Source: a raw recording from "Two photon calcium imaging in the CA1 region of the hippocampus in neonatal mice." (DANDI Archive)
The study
The authors image CA1 in awake, head-fixed mouse pups aged 5 to 12 days while recording spontaneous movements, to ask how pyramidal cell and interneuron activity relates to the pup's own movements and whether this changes with age.

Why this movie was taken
It is one of many spontaneous-activity recordings, not chosen for what it shows, and may be uneventful. Wild-type (SWISS) pup, postnatal day 7; pyramidal cell layer. GCaMP6s (grey, brighter when calcium rises) was delivered by AAV with a Syn promoter into the ventricle at birth; pyramidal cells and interneurons both express it and no second colour separates them. One panel, a single imaging plane. The clip is a 59.48 s excerpt, 170 frames about 0.35 s apart, each averaging 3 raw frames; motion-corrected by the authors, edges trimmed, lightly smoothed, fixed contrast. Pixels are nominally 1 µm after 2x enlargement; orientation may be rotated or mirrored. No stimulus. Recorded movements: twitches at 2.8, 13.7, 19.0, 47.3 and 56.1 s; long movements at 28.2-33.0 s; unclassified at 7.9-9.6 s. Movement can shift the focal plane, so brightness changes are not always calcium.

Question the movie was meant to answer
Which cells, if any, change in brightness, when, and does this have any relation in time to the pup's movements?

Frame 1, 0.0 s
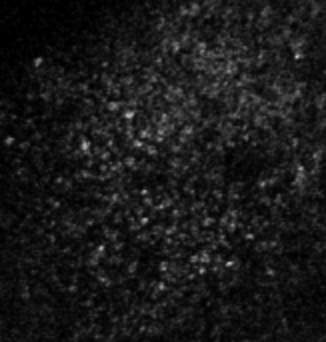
At one week after birth, CA1 is still being wired. Its tightly packed pyramidal cells receive excitation from CA3 and entorhinal cortex, while local interneurons are still building their perisomatic synapses onto them. When a neuron fires, calcium enters through voltage-gated channels and GCaMP6s brightens, then fades over a second or more, so one burst should span several frames, although isolated spikes may be missed. In other work on newborn rodents, muscle twitches send sensory feedback through the spinal cord and cortex to the hippocampus, where early sharp waves and synchronous bursts often follow. This recording asks whether CA1 cells are recruited around the pup's own movements, with the first twitch due at 2.8 s.

At this moment the layer looks mostly quiet: many cell-sized somata and neuropil glow faintly, and only scattered cells stand out, with no sign of a population-wide burst. Those brighter cells may be firing, recovering from earlier firing, or simply expressing more indicator or lying better in focus; one frame cannot separate these. Nor can brightness alone identify interneurons, since the Syn promoter labels both classes. The darker margins probably reflect uneven expression, or tissue curving out of the plane, rather than silent cells.

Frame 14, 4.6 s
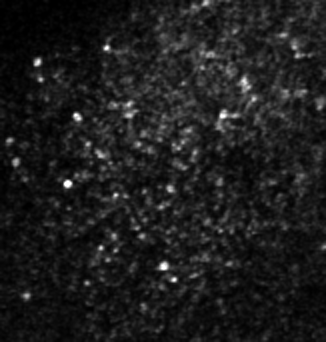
CA1 shifts from sparse firing to a broader, still scattered recruitment after the 2.8 s twitch. Before it, a few neurons were already active: two near neighbours in the middle of the layer had lit by 1.4 s and stayed bright at 2.1 s, so firing here does not require a movement. At 3.2 s the tissue looks smeared, probably by the twitch itself, and few cells stand out. Separate somata then begin to brighten at 3.9 s, and many more are bright by 4.6 s, while most neighbours stay dim.

That patchy rise, with landmark cells back in place, favours calcium entry over a focal shift, though a residual shift could contribute. The delay of over a second fits sensory feedback plus GCaMP6s's slow rise, but one twitch cannot show cause. One newly bright cell shows processes running within the layer, suggesting an interneuron, since pyramidal dendrites mostly leave it at a steep angle.

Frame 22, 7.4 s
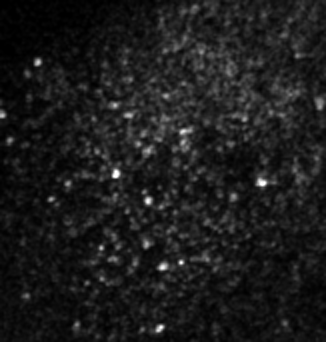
CA1 moves from the post-twitch recruitment to a rolling sequence in which different neurons fire one or a few at a time. Most cells lit at 4.6 s dim over the next 1 to 3 s, as expected for GCaMP6s once firing stops and calcium is cleared. Meanwhile others switch on: a close pair and a few scattered cells by 5.6 s, one mid-layer cell by 6.3 s, another by 7.0 s and one more at 7.4 s. Each rises while its neighbours hold steady, so a focal shift is unlikely.

No movement is recorded here, and the latest onsets precede the one at 7.9 s, so this is probably ongoing local or entorhinal drive. A couple of cells stay bright throughout, through repeated firing or high baseline signal.

The earlier interneuron suggestion now looks weaker: several active cells, including the one lit at 7.0 s, show processes pointing the same way, as obliquely cut pyramidal dendrites might.

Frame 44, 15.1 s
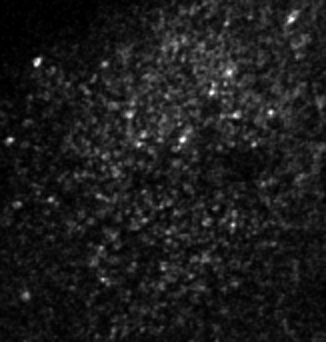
CA1 fades, is recruited again during the 7.9-9.6 s movement, runs down to near silence, then recruits another scattered group after the 13.7 s twitch. The movement smears the tissue at 8.4 s. From 8.8 to 10.2 s about thirty neurons switch on, most of them not among those lit just before, which is as many as joined after the 2.8 s twitch. Because older cells are fading, the number active at once barely rises. One mid-layer neuron is bright by 8.8 s, strongest from 9.2 to 9.9 s, and dims over several seconds, fitting a burst followed by calcium clearance. Few cells turn on from 10.6 to 13.4 s, so the lull begins before the twitch and is not caused by it. Immature hippocampus often alternates silence with bursts.

After another smear at 14.1 s, new somata brighten from 14.8 s, and by 15.1 s some fifteen are active, mostly where the neuropil is brighter. An isolated cell at the layer's edge, which also rose after the 2.8 s twitch and again by 9.2 s, brightens once more. Refocusing after the smear may add to this, but it ends brighter than before each movement and then fades over seconds, as calcium would. Three movements have now each been followed by recruitment about a second later, which strengthens the case for sensory feedback, though spontaneous bursting remains possible.

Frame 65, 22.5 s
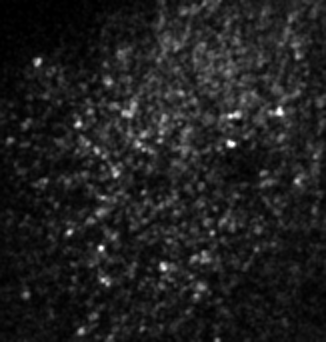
CA1 passes its activity to a second set of neurons, falls quiet, is recruited about a second after the 19.0 s twitch, then recruits a further group at 22.2-22.5 s. By 16.2 s some cells lit at 15.1 s have dimmed while new ones flare, including two near neighbours, so the earlier response is a staggered sequence rather than one synchronous volley. Most dim by 17.6 s, and the lull again precedes the twitch.

The tissue smears at 19.4 s. At 20.1 s about fourteen neurons switch on together, and by 20.8 s some 35 are active, up from about ten. One lower-layer neuron appears in that step, is strongest at 20.4-20.8 s and dims by 22.5 s, a clear calcium transient. The isolated cell at the layer's edge rises again too, as after each earlier movement. This onset, 1.1 s after the twitch, matches the delays at 2.8 and 13.7 s and so strengthens the sensory-feedback reading. Activity then sags before new neurons join from 21.8 s, 3 s after the twitch and too late to be a simple echo of it; spontaneous network drive or continuing reverberation fits better. Some cells return: one lit at 15.1 s fires again by 20.1 s, and its immediate neighbour is bright by 22.2 s, so membership partly overlaps between episodes.

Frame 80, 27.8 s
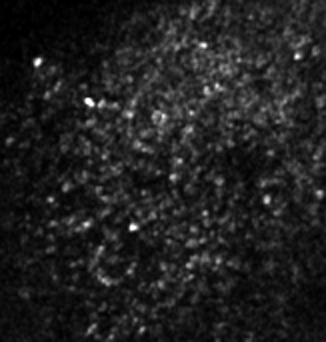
CA1 finishes the 22.5 s episode, falls quiet, then launches its broadest burst so far just before the long movement logged at 28.2 s. The earlier episode hands over rather than ending at once: by 23.2 s several cells have dimmed while others flare, including a small cluster at one side of the layer. Most have faded by 25.3 s, consistent with calcium clearance. One persistently bright cell keeps its fine process visible throughout, so loss of focus is unlikely to explain the lull.

Single neurons restart from 26.0 s and another by 26.7 s. The isolated cell at the layer's edge climbs from 27.1 s. About fourteen neurons join at 27.5 s and over twenty more at 27.8 s, bringing the active number near fifty, above any earlier episode. One belonged to the 23.2 s cluster, so cells can rejoin within about 5 s. With no recorded movement since 19.0 s, feedback from a logged movement cannot easily explain this onset. Spontaneous network drive or input linked to the coming movement is possible. Undetected early motion remains possible too, but the tissue shows none of the smearing that followed the twitches, so these rises are probably calcium.

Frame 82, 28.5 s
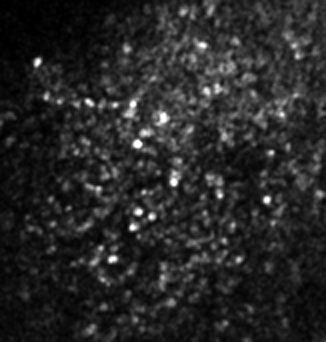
CA1 builds the burst that began before the movement into the largest so far, with some eighty neurons active as the long movement starts at 28.2 s. One mid-layer cell goes from dim to strongly bright within one frame. Two close neighbours of an already bright cell climb in two steps, as does another neuron lower in the layer, while many cells between them stay dim. Such staggered, cell-by-cell rises favour calcium entry. Because recruitment is already under way at movement onset, feedback from the logged movement cannot have started it. Shared network drive or a movement-related command could produce both, and feedback might now add to the burst.

A row of cell-sized spots lights outward from the cell that began it at 27.5 s, first on one side and then, by 28.5 s, on the other. Each follows its own course, so they are probably separate neurons, although swellings along one process cannot be excluded. The texture of the quiet tissue does not smear or change here as it did at the twitches, so a shift of the plane is not needed to explain them. One neuron from the earlier pulse is dimming, so membership keeps turning over.

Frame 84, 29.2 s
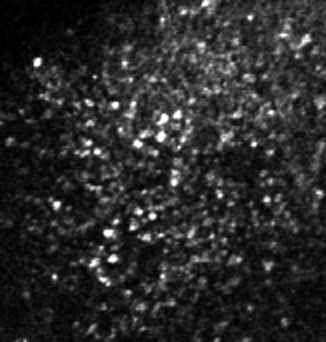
CA1 brings its burst to a peak about one second into the long movement, with more than a hundred neurons active at once, over three times the number after any earlier twitch. New cells join fastest at 28.9 s, about thirty in that step, and then more slowly at 29.2 s. One lower-layer neuron lights by 28.9 s and is brighter at 29.2 s. A pair to one side of mid-layer rises in the same two steps, while two cells beside the ring-shaped one and another near the layer's edge become strong only at 29.2 s. Two members of the earlier trio and a separate close pair dim meanwhile, so even at its peak the population hands activity on rather than firing as one volley.

Several rises build across frames while the texture of quiet tissue stays the same, which favours calcium. The ring-shaped cell also stays bright, making a real transient there more likely than a one-frame artefact. The isolated edge cell is near its own peak. Sensory feedback from the movement has now had time to contribute, probably adding to the network drive that began the burst.

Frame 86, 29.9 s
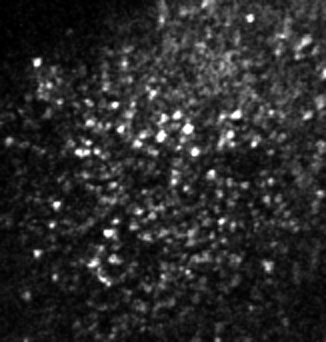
CA1 has passed the peak of its burst 1.7 s into the long movement: it still drafts in new neurons, mainly in mid-layer, but fewer each step, so losses now outnumber gains. About 110 cells remain active, against some 125 at 29.2 s. One neuron beside the established bright group switches on strongly by 29.6 s and is brighter still at 29.9 s. Its lower neighbour, a cell farther along the layer and an isolated cell near the lower edge climb over the same two steps. Another pair toward the far side becomes prominent mostly at 29.9 s. Meanwhile the close pair that was bright lower in the layer dims, and one member of the mid-layer group weakens.

Opposite changes in near neighbours, with the quiet tissue's texture little changed, favour calcium entry over a uniform focal shift. Fine processes appear only at 29.6 s, so slight refocusing may still add to some changes. Recruitment is slowing while the pup keeps moving, so continued feedback does not hold it at its peak; inhibition, adaptation or fading network drive could each be taking over.

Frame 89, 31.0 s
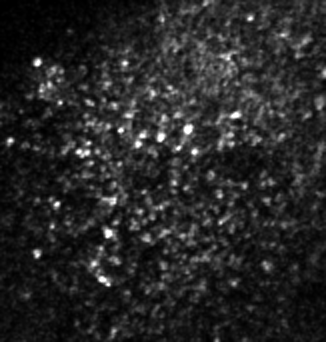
CA1's burst keeps winding down while the pup is still moving, with about 85 neurons active at 31.0 s. Several mid-layer neurons that lit during the movement fade stepwise over about a second, including cells above the established bright group and one just below the layer's middle. This pace fits reduced firing followed by calcium clearance and GCaMP6s decay. That last cell ends as a faint ring, as expected when the indicator is largely excluded from the nucleus. Its outline survives, so it probably dimmed rather than left the plane.

The brightest mid-layer neuron stays strong and the texture of the quiet tissue is unchanged, also arguing against a general focal loss. Only a few structures gain: an elongated one lower in the layer by 30.3 s, and a small spot beneath the brightest neuron. A fine process seems to join that spot to the neuron, so it may be a dendrite.

Continuing movement does not sustain the recruitment that peaked a second after it began. Spike adaptation, synaptic depression or GABAergic inhibition could be ending the burst.

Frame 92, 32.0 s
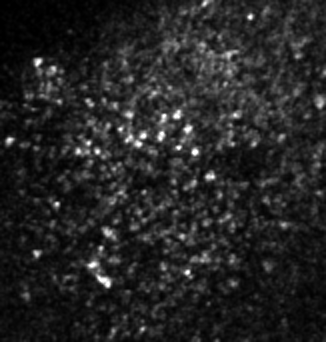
CA1's burst goes on shrinking while the pup is still moving, from about 85 active neurons at 31.0 s to some 65 at 32.0 s, yet a trickle of other cells still joins or rejoins, so turnover continues. A ring-like cell just below mid-layer brightens again from 31.3 s and is stronger by 31.7 s. A neuron in the upper mid-layer group follows a similar course, its neighbour gains by 31.3 s, and a cell in the group to one side brightens by 31.7 s. Meanwhile the brightest mid-layer neuron and a strongly lit lower-layer cell fade over several frames, while the elongated structure just beneath that cell grows brighter. These opposite changes in near neighbours favour staggered firing and calcium clearance over a uniform focal shift.

The spot beneath the brightest neuron stays fairly bright as that soma dims, so it is less likely to be its dendrite and may be a separate cell. Two more cells stand out only at 32.0 s, too late to judge. Recurrent excitation, continuing entorhinal drive or sensory feedback could each sustain this turnover.

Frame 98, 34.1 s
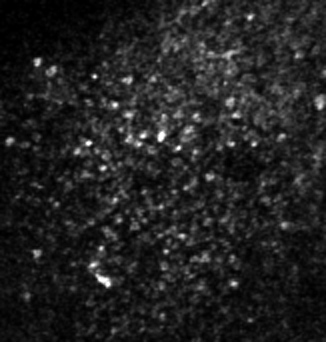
CA1 carries its rolling activity past the end of the long movement at 33.0 s, so this turnover does not need ongoing movement. One upper-middle neuron brightens from 32.7 s, peaks at 33.1 s and then dims. A mid-layer neuron that was already active intensifies at 33.1 s and stays strong through 34.1 s, suggesting repeated firing. Three neurons above that group emerge around 33.4-33.8 s, and a few others stand out only at 34.1 s. Meanwhile several cells to one side of the strengthening neuron fade over one to two seconds, as expected from reduced firing and GCaMP6s decay.

These opposite changes among near neighbours favour calcium over a uniform focal shift. One upper cell, however, loses most of its brightness by 32.4 s, unusually fast for GCaMP6s decay, so refocusing may contribute there.

The new onsets could reflect delayed feedback or a response to movement ending, but similar handovers occurred during quiet periods, so recurrent or entorhinal drive is at least as plausible.

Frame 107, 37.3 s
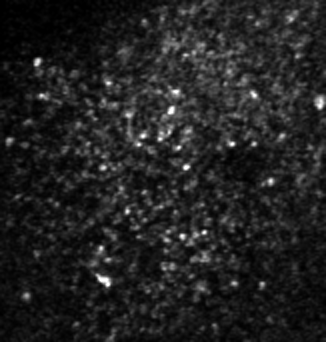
CA1 keeps handing activity between neurons for over four seconds after the long movement ended, with no further movement recorded. By 35.2 s several cells active at 34.1 s have faded, including one below mid-layer and one near the layer's side, while a lower-layer neuron flares at 35.2 s and then dims over about a second. Two pairs of changes then stand out: by 35.9 s isolated cells near the layer's edges switch on and mostly persist, and at 36.6 s an upper-middle neuron lights, followed at 37.3 s by its close neighbour and a few scattered others.

The strong mid-layer neuron stays bright to 35.9 s, then declines over the next second, fitting an end to repeated firing and slow GCaMP6s decay. Steady landmark cells argue against a focal shift, though cells appearing only at 37.3 s await confirmation.

Feedback from the finished movement is now an unlikely sole driver; recurrent or entorhinal input probably sustains the sequence.

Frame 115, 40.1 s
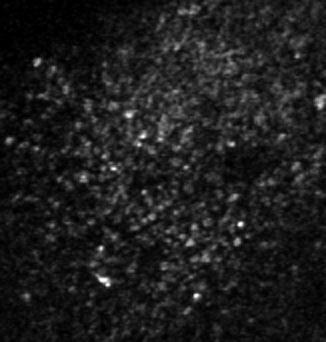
CA1 runs down from the 37.3 s episode, roughly halving its active neurons by 39.1 s, and a few different cells then switch on without halting the decline, all without a recorded movement since 33.0 s. The wind-down is staggered. The upper-middle neuron and its neighbour, bright at 37.3 and 37.7 s, are dim by 38.4 s, while a mid-layer neuron below them fades over about two seconds, a pace that better fits calcium clearance and GCaMP6s decay. Two neurons toward one side meanwhile rise, strongest around 38.4 s, and then dim, so activity is still being handed on as it thins.

Between 39.1 and 39.8 s, a mid-layer neuron next to a dimmer, steady cell switches on, as do two lower-layer neurons; all three remain bright at 40.1 s. A neuron bright at 37.3 s also brightens again, so some cells rejoin within seconds. Yet losses match or exceed these gains, and fewer cells are active at 40.1 s than at 39.4 s. The persistent cells, one with its fine process, argue against general focal loss. These late recruits probably reflect residual recurrent or entorhinal drive, too weak to rebuild an episode, with adaptation or inhibition possibly limiting it.

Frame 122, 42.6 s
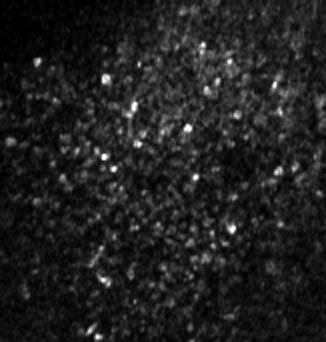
CA1 lets its last recruits fade, reaches its quietest point since the long movement, then starts a broad new burst more than nine seconds after the last recorded movement. The mid-layer neuron and both lower-layer neurons lit at 40.1 s fade by about 41.5 s, while one isolated lower-layer cell rises, peaks near 41.5 s and declines. At 41.9 s a few mid-layer neurons begin to brighten; they are strong by 42.2 s. By 42.6 s many more have joined, including an upper-layer group and a cell that was only faint one frame earlier.

Recruitment accelerates, with about seven, thirteen and then more than twenty neurons joining in successive frames, and is still climbing at 42.6 s, when nearly fifty are active. This resembles the build-up before the long movement, but no movement is logged here. A shared entorhinal or CA3 input amplified by local recurrence could produce it; in newborn rats entorhinal firing precedes CA1 firing in early sharp waves (PMC11082381). Twitch feedback is an unlikely trigger. Stepwise rises in tissue whose texture barely changes favour calcium, although a linear process sharpening lower in the layer leaves slight refocusing possible, and cells appearing only at 42.6 s need confirmation.

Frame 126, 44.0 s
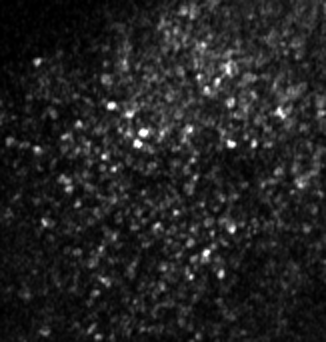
CA1 goes on building its burst to about 43.3 s, when nearly eighty neurons are active, then holds it close to that level by swapping members, still without a recorded movement. One cell in the upper-left group switches on within a frame at 43.3 s and stays strong. An upper-layer neuron and a lower-layer one climb from about 43 s and hold. By 43.6 s a mid-layer cell flares from a faint outline. Its close neighbour, already moderately active, dims and then brightens sharply at 44.0 s, suggesting renewed firing. Two cells farther along the layer also join at 43.6 s.

Many of the first members fade meanwhile. A mid-layer pair and the neuron near them decline gradually, as calcium clearance predicts, but two others drop within a frame or so, fast for GCaMP6s, so slight refocusing may contribute. Largely unchanged texture in quiet tissue argues against a wholesale shift.

The burst therefore looks less like one shared volley than a recruitment that accelerates over more than a second and then sustains itself by turnover, probably through local recurrence or continuing entorhinal or CA3 drive.

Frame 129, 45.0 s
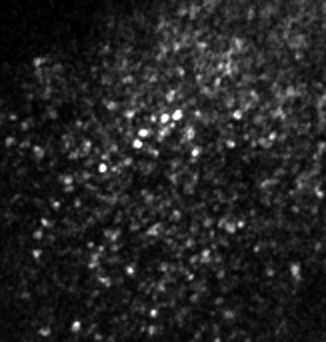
CA1 carries its burst into a third wave, twelve seconds after the last recorded movement and over two seconds before the next twitch. In mid-layer, two adjacent neurons appear as faint rings at 44.3 s; one is bright by 44.7 s and the other catches up at 45.0 s. Because both somata were already in the plane, these rises fit calcium entry from firing. A neuron lower on one side flares from 44.3 s, and two others farther along the layer join by 44.7 s and stay bright.

Meanwhile an upper-left neuron and a group higher in the layer fade over about a second, as calcium clearance predicts, while an already active close pair stays strong, probably through repeated firing. An isolated cell near the edge dims as a fine process beside it becomes clearer, so slight refocusing may contribute there.

The near-simultaneous rise of neighbours could reflect shared input or local coupling, but a single pair cannot distinguish these from chance.

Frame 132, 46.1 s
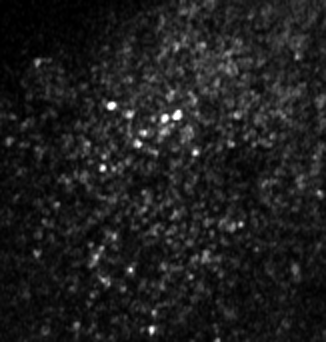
CA1 winds down its long burst before the 47.3 s twitch, so, as in earlier lulls, the decline starts without a recorded movement. Two adjacent mid-layer neurons that were bright at 45.0 s fade in small steps, as do several cells farther along the layer and one near the lower edge. Their gradual loss over about a second fits calcium clearance after firing slows. Diffuse neuropil glow also weakens, probably because dendrites and axons are less active, although a slight focal change could contribute.

Only two neurons clearly join. One near the lower edge rises by 45.4 s and stays bright while its close neighbour dims. Another, in the upper-middle layer, is faint until 45.4 s, brightens at 45.8 s and is strong by 46.1 s. These opposite changes beside stable cells favour calcium entry over a uniform focal shift. The bright mid-layer pair persists, probably through continued firing, but display saturation could hide some decay. Fading shared drive, adaptation or inhibition could all explain the shrinking recruitment.

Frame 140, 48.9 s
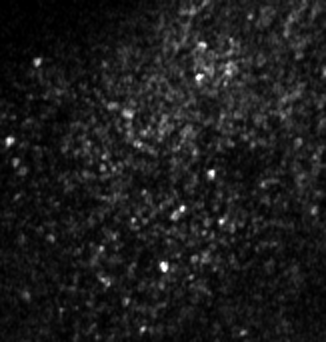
CA1 completes its burst's decline, then recruits a different scattered set of neurons after the 47.3 s twitch. The bright mid-layer pair starts dimming by 46.5 s, is much weaker by 47.2 s and is barely distinct by 48.6 s. This fits slowing firing and calcium clearance, beginning before the movement. A neuron near one edge already rises before the twitch and keeps brightening, so not all recruitment follows it.

The tissue looks smeared at 47.5-47.9 s, probably from motion. By 48.6 s a cell below mid-layer, another lower down and two upper-layer sites are bright, and the isolated edge cell, which rose after each earlier twitch, has risen again. At 48.9 s an upper-layer neuron and two lower-layer ones join, while most neighbours stay dim. This staggered, local pattern favours calcium, but altered fine structure suggests some refocusing, so the newest cells need confirmation.

The delay of just over a second resembles those after the 2.8, 13.7 and 19.0 s twitches and strengthens the sensory-feedback case. Somatosensory stimuli evoke early sharp waves within about 0.2 s in newborn rats (PMC10217913), so much of the remaining delay would have to come from the twitch lasting longer than its logged onset, slow GCaMP6s rise and network build-up. Bursts without movement still leave spontaneous entorhinal or CA3 drive plausible.

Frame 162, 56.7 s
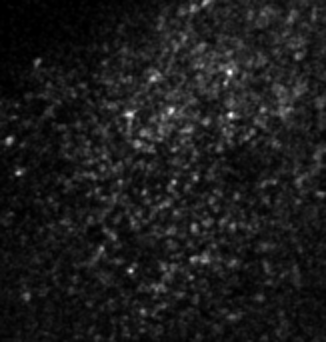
CA1's post-twitch group grows to about thirty active neurons by 49.6 s, runs down to near silence, restarts without a recorded movement, then shows a few newly bright cells just after the 56.1 s twitch. Two upper-layer neurons bright at 48.9 s are still strong at 50.3 s, supporting real firing, while a mid-layer neuron dims as others nearby brighten. Only a handful remain distinct at 52.8 s; a bright lower-layer neuron fades over about four seconds, fitting slowing firing and calcium clearance. The persistent mid-layer cell with its fine process argues against wholesale focal loss.

From 53.5 to 54.6 s about twenty-five neurons light, including a small cluster beside that cell and another lower-layer neuron. The cluster is dim by 55.3 s, while the lower neuron outlasts it. With no movement logged, this episode is nearly as large as some that follow twitches, so spontaneous local or entorhinal input can recruit CA1 just as widely. A few more cells light at 55.6-56.0 s, still ahead of the twitch.

At 56.7 s, several scattered cells stand out 0.6 s after the twitch, one already rising at 56.3 s, a little sooner than most earlier post-twitch recruitment. Fine structure looks softer, so refocusing may contribute, and the pre-twitch activity makes these first cells hard to assign to it.

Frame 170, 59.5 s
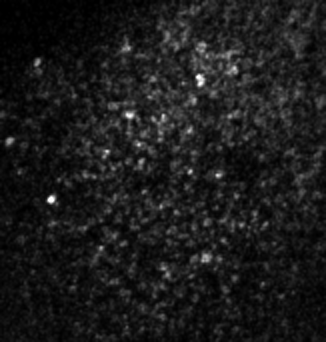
CA1 follows the 56.1 s twitch with its broadest post-twitch episode, again a staggered sequence rather than a single volley: about twenty neurons join at 57.0 s, and nearly fifty are active at 57.7 s. The cells just lit at 56.7 s are real participants: two mid-layer neurons and one above them are brighter at 57.0 s, then fade at different rates. By 57.7 s an upper-layer neuron with a short process is strongly bright, and it dims from about 58.4 s to the end, as calcium clearance predicts. Another upper neuron emerges at 58.1 s and stays strong, while a tight mid-layer cluster peaks at 58.4 s and fades. An isolated cell near one edge lights by 58.4 s and persists. The long-bright cell keeps its fine process, so refocusing cannot explain this turnover, though motion may blur 57.7 s.

All five twitches were thus followed by scattered recruitment starting about a second later, and the isolated edge cell that rose after the first four brightens again from 57.0 s. This is consistent with sensory feedback. Comparable or larger bursts without recorded movement suggest that feedback adds to, or biases, ongoing spontaneous entorhinal, CA3 or local drive. One minute cannot establish that link, nor separate pyramidal cells from interneurons.

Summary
Postnatal day 7 CA1 works here as an immature, intermittently driven network. Excitation, probably from CA3, entorhinal cortex and local recurrence, recruits scattered neurons, and adaptation or inhibition may end each episode. GCaMP6s turns each cell's firing into a rise over one or a few frames and a fade over seconds.

The layer starts mostly quiet, with a few active cells by 1.4 s. About thirty to fifty neurons light at once after each of the five twitches (onsets near 3.9, 14.8, 20.1, 48.6 and 57.0 s), and about thirty switch on at 8.8-10.2 s, during and just after the unclassified movement. The dominant event is the burst around the long movement: it starts at 27.5-27.8 s, before the logged onset, peaks at 29.2 s with over a hundred active neurons, and declines from then on although the pup moves until 33.0 s. Episodes without recorded movement occur at 22.2-23.6, 35.5-38.4 and 53.5-54.9 s, and a second large burst of nearly eighty cells runs from 41.9 to 46 s. Near-silent lulls separate many of them.

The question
Largely answered for timing, not for cause. Several hundred cell-sized sites change brightness at least once, and opposite changes in neighbours, with stable texture in quiet tissue, make calcium the best reading for most. The tissue smears for a frame or two at every twitch and at 8.4 s, but not detectably during the long movement. New activations rise about 1 s after all five twitches: some 30 per twitch at 0.7-1.8 s, against 20 expected when the twitch times are slid along the record. That excess is suggestive rather than firm (p about 0.1; about 0.03 if the long-movement burst is left out). Movement is not necessary: the 41.9-46 s burst had none recorded, and another recording of this pup shows several bursts with only two logged twitches. The long-movement burst began first, so a shared drive is as likely as feedback there. Five twitches, unlogged small movements and unseparated cell classes limit the answer.

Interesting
1. Bursts travel as handovers. From 41.9 s recruitment accelerates to 43.3 s, then new neurons join to 45.0 s as earlier ones fade. The groups lit after the 2.8 and 13.7 s twitches share few members, little more than chance. This could be recurrent propagation or successive input volleys. I am fairly confident of the turnover, but not of any fixed order. Faster imaging with spike inference, tests for repeated sequences against shuffled data, and CA3 or entorhinal silencing would help.

2. Close neighbours sometimes light together, such as the mid-layer pair bright at 44.0 s, and a row of cell-sized spots lights outward from one cell at 27.5-28.9 s, each with its own time course. They might share input, gap junctions or lineage, or the row might be swellings on one process. Confidence is low, because neuropil contamination and chance could mimic it. Neuropil-corrected correlation against distance, gap-junction block and paired recordings could separate these.

3. Two isolated cells at the layer's margin brighten after all five twitches and by 9.2 s; one of them also climbs from 27.1 s, before the long movement. Shifting the twitch times gives about 0.1 such cells by chance. They could be interneurons or other cells with reliable movement-related input, while most neurons join only some episodes. Refocusing after each smear could add to the rise, but they end brighter than before the movement and fade over seconds. Confidence is moderate for the pattern, low for identity. A red interneuron label, more twitches and fast volumetric imaging would test this.

